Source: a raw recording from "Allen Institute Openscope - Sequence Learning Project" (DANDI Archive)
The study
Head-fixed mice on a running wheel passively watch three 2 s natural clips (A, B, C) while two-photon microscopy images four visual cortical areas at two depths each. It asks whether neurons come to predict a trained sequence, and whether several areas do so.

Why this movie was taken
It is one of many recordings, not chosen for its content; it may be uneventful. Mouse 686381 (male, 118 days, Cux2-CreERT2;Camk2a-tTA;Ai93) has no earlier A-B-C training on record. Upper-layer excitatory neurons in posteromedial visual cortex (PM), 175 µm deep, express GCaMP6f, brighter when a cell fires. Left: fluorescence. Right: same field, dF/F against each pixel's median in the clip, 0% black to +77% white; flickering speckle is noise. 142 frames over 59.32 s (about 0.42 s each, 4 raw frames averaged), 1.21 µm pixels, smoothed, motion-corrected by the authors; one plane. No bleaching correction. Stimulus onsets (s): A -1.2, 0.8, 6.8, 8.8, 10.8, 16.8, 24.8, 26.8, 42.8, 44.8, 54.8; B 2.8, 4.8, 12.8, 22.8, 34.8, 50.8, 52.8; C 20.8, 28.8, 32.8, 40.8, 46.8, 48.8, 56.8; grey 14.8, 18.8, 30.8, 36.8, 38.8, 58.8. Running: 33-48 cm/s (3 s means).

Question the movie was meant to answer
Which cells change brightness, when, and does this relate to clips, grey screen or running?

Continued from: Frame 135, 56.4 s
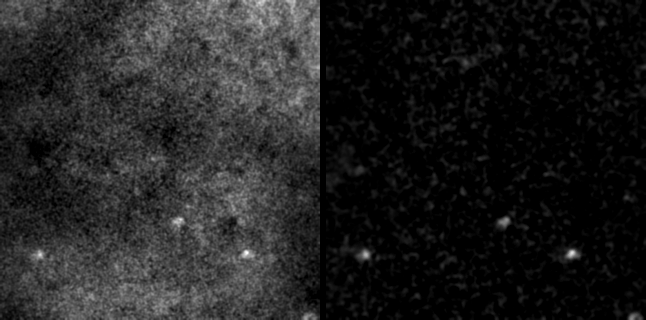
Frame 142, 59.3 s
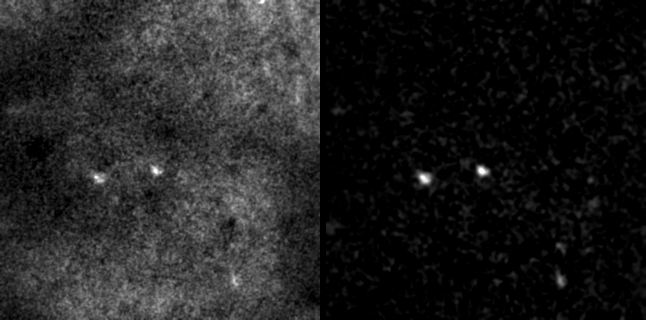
PM clears its A ensemble and plays clip C's relay once more, then recruits grey-associated cells when the film ends. The A cells are dim as C begins. By 0.4 s into C the upper-left cell is on with a lower-right partner; by 1.3 s it has weakened and the left-edge cell is active, strengthening by 1.7 s as the late-C lower cell starts to rise. That familiar order, now directly after A, again favours film-timed drive.

The late-C cell saturates 0.1 s into grey but falls to about a third of the ceiling by 0.5 s, consistent with a burst straddling the switch and then GCaMP6f decay. By then two cells, left of centre and near centre, have switched on within one frame. The left one is probably the recurrent grey cell, now seen at all five clip-to-grey changes, which supports an offset response. The other lies about 16 µm from the central A cell but is a separate neuron, at most faint in earlier greys, so its tuning is uncertain.

With running fast throughout, the changing ensembles follow visual events better than locomotion, though running may still alter their gain. Order prediction remains untested here.

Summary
Upper-layer excitatory neurons in PM represent each clip as a relay: a few cells fire briefly, hand over to others, and darken as GCaMP6f decays.

- Clip A: Central and corner cells and a source above centre lead, the lower-central cell peaks near 0.9 s, and late lower-right and lower-left cells follow (0.8–2.8, 16.8–18.5, 54.8–56.4 s).
- Clip B: A source above centre peaks near 0.6 s, the right-hand cell and variable lower partners are active from about 0.5 to 1.5 s, then a pair near the centre (2.8–6.8, 34.8–36.8, 50.8–54.7 s).
- Clip C: An upper-left cell, a left-edge cell and a late lower cell fire in turn (32.8–34.9, 40.8–42.9, 56.8–59.3 s). The last often spills into the next condition.
- Grey: A left-of-centre cell comes on within about 0.6 s of film ending. A small upper cell and an upper-left cell follow late in each of the first four clip-to-grey periods. Neuropil dF/F usually falls. The left-of-centre cell was silent soon after grey repeated at 38.8 s, favouring film offset over blank-screen drive.

These orders survived changes of preceding condition, while participation and amplitude varied.

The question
The movie answers this partly. Different cells follow A, B, C and grey, usually at fixed delays: the early-A source appeared in all ten A clips that start in the movie, the right-hand and early-B cells in all seven B clips, and the upper-left and left-edge cells in all seven C clips. The left-of-centre cell appeared at all five clip-to-grey changes. Brief film-timed firing fits electrode recordings, in which nearly all AM–PM neurons preferred particular movie segments [PMC10619982]. Stereotyped eye movements could still contribute. Selectivity is not absolute: the lower-central A cell glowed weakly in B at 14.7 s. Running was always fast, so its effect cannot be judged. Sequence prediction remains untested. Few repeats, the display ceiling and 0.42 s sampling limit tuning estimates.

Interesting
1. A grey ensemble without a fixed trigger. At 40.4 s, during continuous grey, the left-of-centre cell, an upper neighbour and right-side cells fired together, and background dF/F rose. The right-side members also fired 0.6–1.0 s into the second grey and 0.3 s into the third, but not early in the first or fourth. Internal state or eye movements may recruit them; anticipation of C is unsupported. I am confident of the events, not their cause. Long, unpredictable grey periods with pupil and eye tracking would test this.

2. A slow grey phase. A top-edge cell reached the display ceiling about 0.8–1.6 s into three of the first four clip-to-grey periods and, at 37.9–39.5 s, held there for about 1.6 s before ending during grey. With the late upper and upper-left cells, it suggests slow network recovery after film offset or timing within the blank. The phase is clear; the cause is not, and the top-edge cell is clipped by the field. Varied grey durations and a shifted field would help.

3. Repetition boosts one A cell. The lower-left A cell was about two to four times stronger in all five A clips that followed another A than in the five that followed B, C or grey, with no overlap. The central A cell tended to do the opposite. Facilitation, or sensitivity to the preceding clip, is likely for this one cell; slow arousal changes are less likely because the two kinds of A alternate. Other membership also varied: one lower-left B partner was strong only in the first two B clips, and two lower-left C neighbours exchanged prominence. Randomised single and repeated clips, still and running, could separate repetition from state.

